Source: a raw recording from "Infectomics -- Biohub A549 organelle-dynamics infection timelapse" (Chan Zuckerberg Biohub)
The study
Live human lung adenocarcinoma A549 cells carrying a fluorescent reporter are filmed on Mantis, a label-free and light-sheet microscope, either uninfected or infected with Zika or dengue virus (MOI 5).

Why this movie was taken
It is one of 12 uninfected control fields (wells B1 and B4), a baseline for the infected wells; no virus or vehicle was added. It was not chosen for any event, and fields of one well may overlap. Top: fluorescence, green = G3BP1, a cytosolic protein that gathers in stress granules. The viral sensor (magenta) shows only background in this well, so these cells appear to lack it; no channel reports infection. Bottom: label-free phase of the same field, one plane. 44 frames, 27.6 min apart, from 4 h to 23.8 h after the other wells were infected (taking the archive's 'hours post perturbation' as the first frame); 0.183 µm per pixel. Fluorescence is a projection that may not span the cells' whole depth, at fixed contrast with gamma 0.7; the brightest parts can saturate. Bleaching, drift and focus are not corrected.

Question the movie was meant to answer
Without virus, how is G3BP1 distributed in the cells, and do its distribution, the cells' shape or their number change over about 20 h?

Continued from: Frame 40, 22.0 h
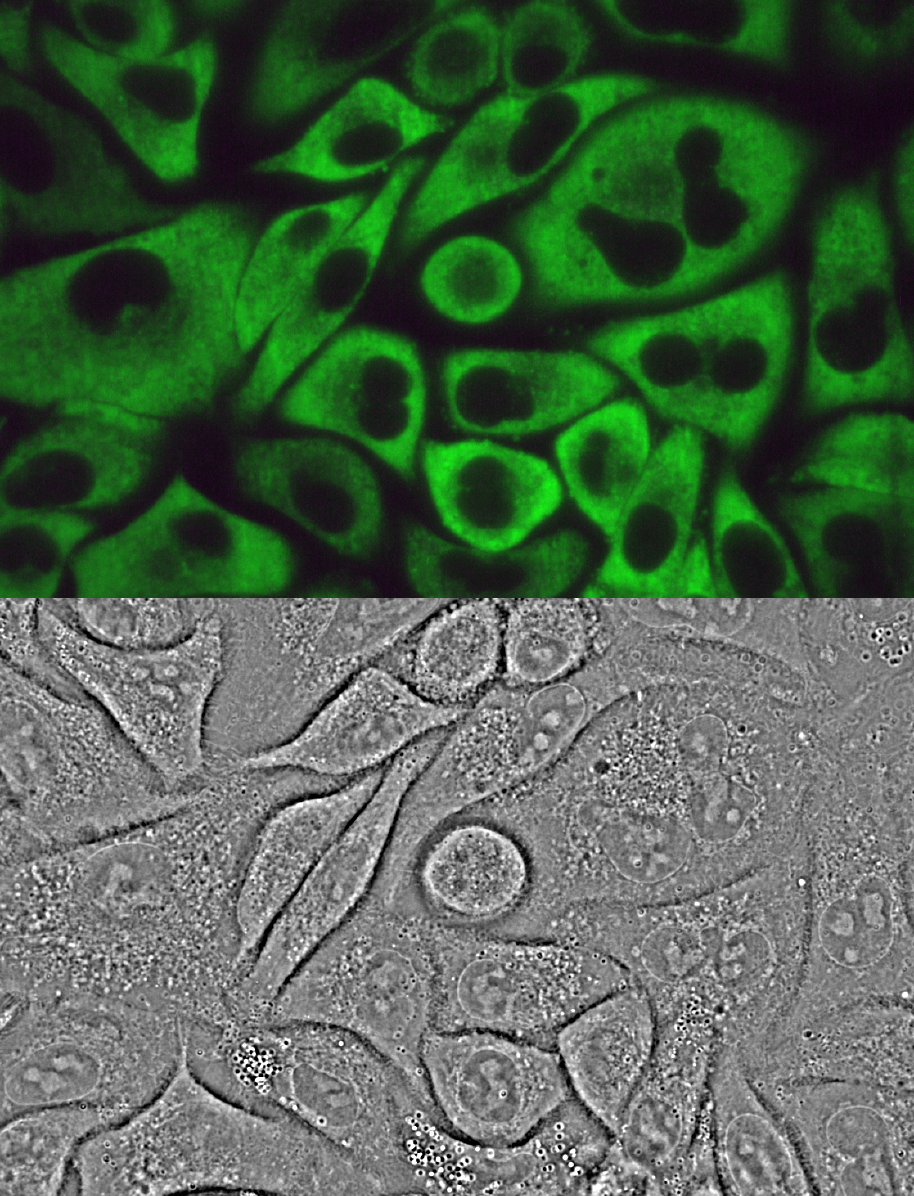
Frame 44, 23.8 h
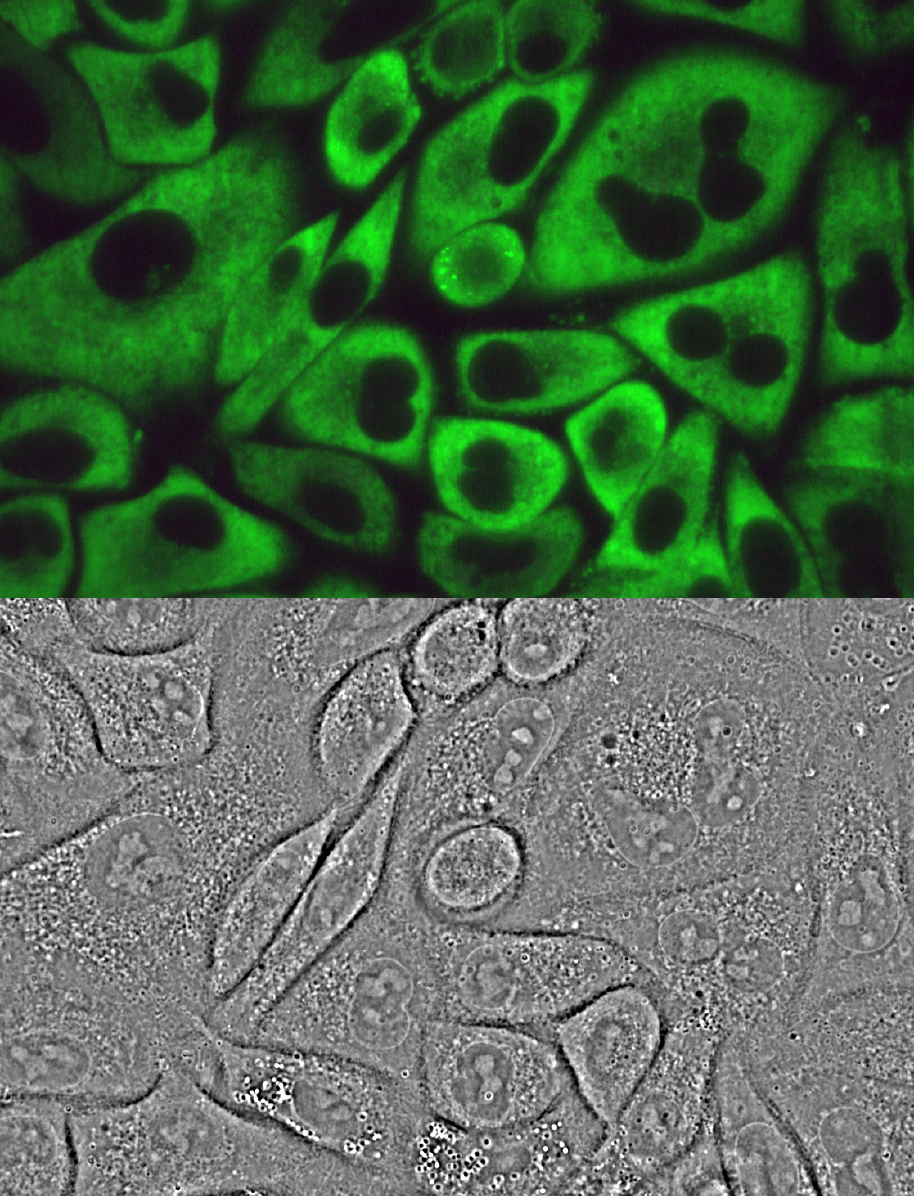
The isolated round cell becomes the exception to this unstressed population, because its G3BP1 condenses into discrete puncta. They are absent at 22.9 h, small and few at 23.3 h, and brighter and more numerous by 23.8 h, mostly on one side of the cytoplasm. The cell shrinks from 22.9 h, just before they appear. These are probably stress granules: long failure to spread, or a slow death, could stall translation, and volume loss would concentrate G3BP1 and favour condensation. Small surface blebs or aggregates would look similar without a second granule marker. Its neighbours stay diffuse in the same medium and light, pointing to a cause within this cell.

The spindle cell above the paired spindles withdraws its tail and becomes a compact oval by 23.3 h, while the upper-left triangular cell broadens again. The merged giant keeps two lobed nuclei, and one older sister again has a blebbed rim. No division is in view, so the baseline ends with G3BP1 diffuse in nearly every cell.

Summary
Without virus, these A549 cells run an ordinary cycle of migration and division while G3BP1 stays dissolved in the cytoplasm, as expected when translation is not broadly stalled. Spread cells keep G3BP1 out of the nucleus. In mitosis it fills the former nuclear region after envelope breakdown, then is excluded again as daughter nuclei re-form.

Divisions come at 4.0–5.4 h, 10.4–10.9 h and 13.2–14.6 h, and probably in two cells cut by the field edge, at 19.2–20.1 h and 20.6–21.5 h. Most daughters begin spreading within about an hour, but one pair born by 4.9 h blebs on and off to the end. Between divisions, cells advance, withdraw tails and fill open substrate.

The binucleate giant enters mitosis at 14.6 h and splits three ways by 15.5 h; two daughters begin to re-merge by 16.9 h and are one cell by 17.4 h, probably through an incomplete abscission. One cell below the cluster blebs from the first frame and collapses into coarse blebs by 16.0 h, probably dying. An isolated cell stays thick and poorly spread throughout, and its G3BP1 forms puncta from 23.3 h.

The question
The movie answers this partly. G3BP1 is diffuse and cytoplasmic in nearly every cell from 4.0 to 23.8 h, with rare puncta and no population-wide granules; the 4.0, 9.5, 16.4 and 23.8 h frames show this. It redistributes transiently in mitosis (14.1 h). One lobed-nucleus cell at the field edge carries one or two bright specks beside its nucleus from about 7.7 to 12.7 h without more appearing, and about nine puncta build up in the isolated cell at 23.3–23.8 h. Shape changes continually through migration and division. Number rises, from very roughly twenty to thirty cells including partial ones, helped by division, but cells cross the field edges, so no growth rate follows. G3BP1 amount cannot be judged because bleaching is uncorrected. Small granules outside the sampled depth could be missed, and one field cannot represent the well.

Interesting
1. The binucleate giant divides three ways, then becomes binucleate again with lobed nuclei (14.6–23.8 h). Extra centrosomes followed by failed abscission could perpetuate abnormal ploidy. I am confident of the three-way split, fairly confident of the merger and unsure of its cause. Labelled centrosomes, histone and membrane, with chromosome counts, would test it.

2. G3BP1 puncta appear in the long-unspread cell as its outline shrinks by about a tenth. They could be stress granules from stalled translation or volume loss, or other aggregates; surface blebs fit less well because several puncta lie inside the outline, near the nuclear region. I lean moderately toward granules. TIA1 and poly(A) RNA co-labelling, cycloheximide to dissolve them, and osmotic shrinkage would separate these.

3. Two sisters bleb for hours after birth while other daughters spread. The blebbing is clear, its cause is not: sustained contractility, failed adhesion or inherited damage are possible. Myosin inhibition, adhesion markers and a caspase reporter would help, across many sister pairs to see whether the behaviour is shared.

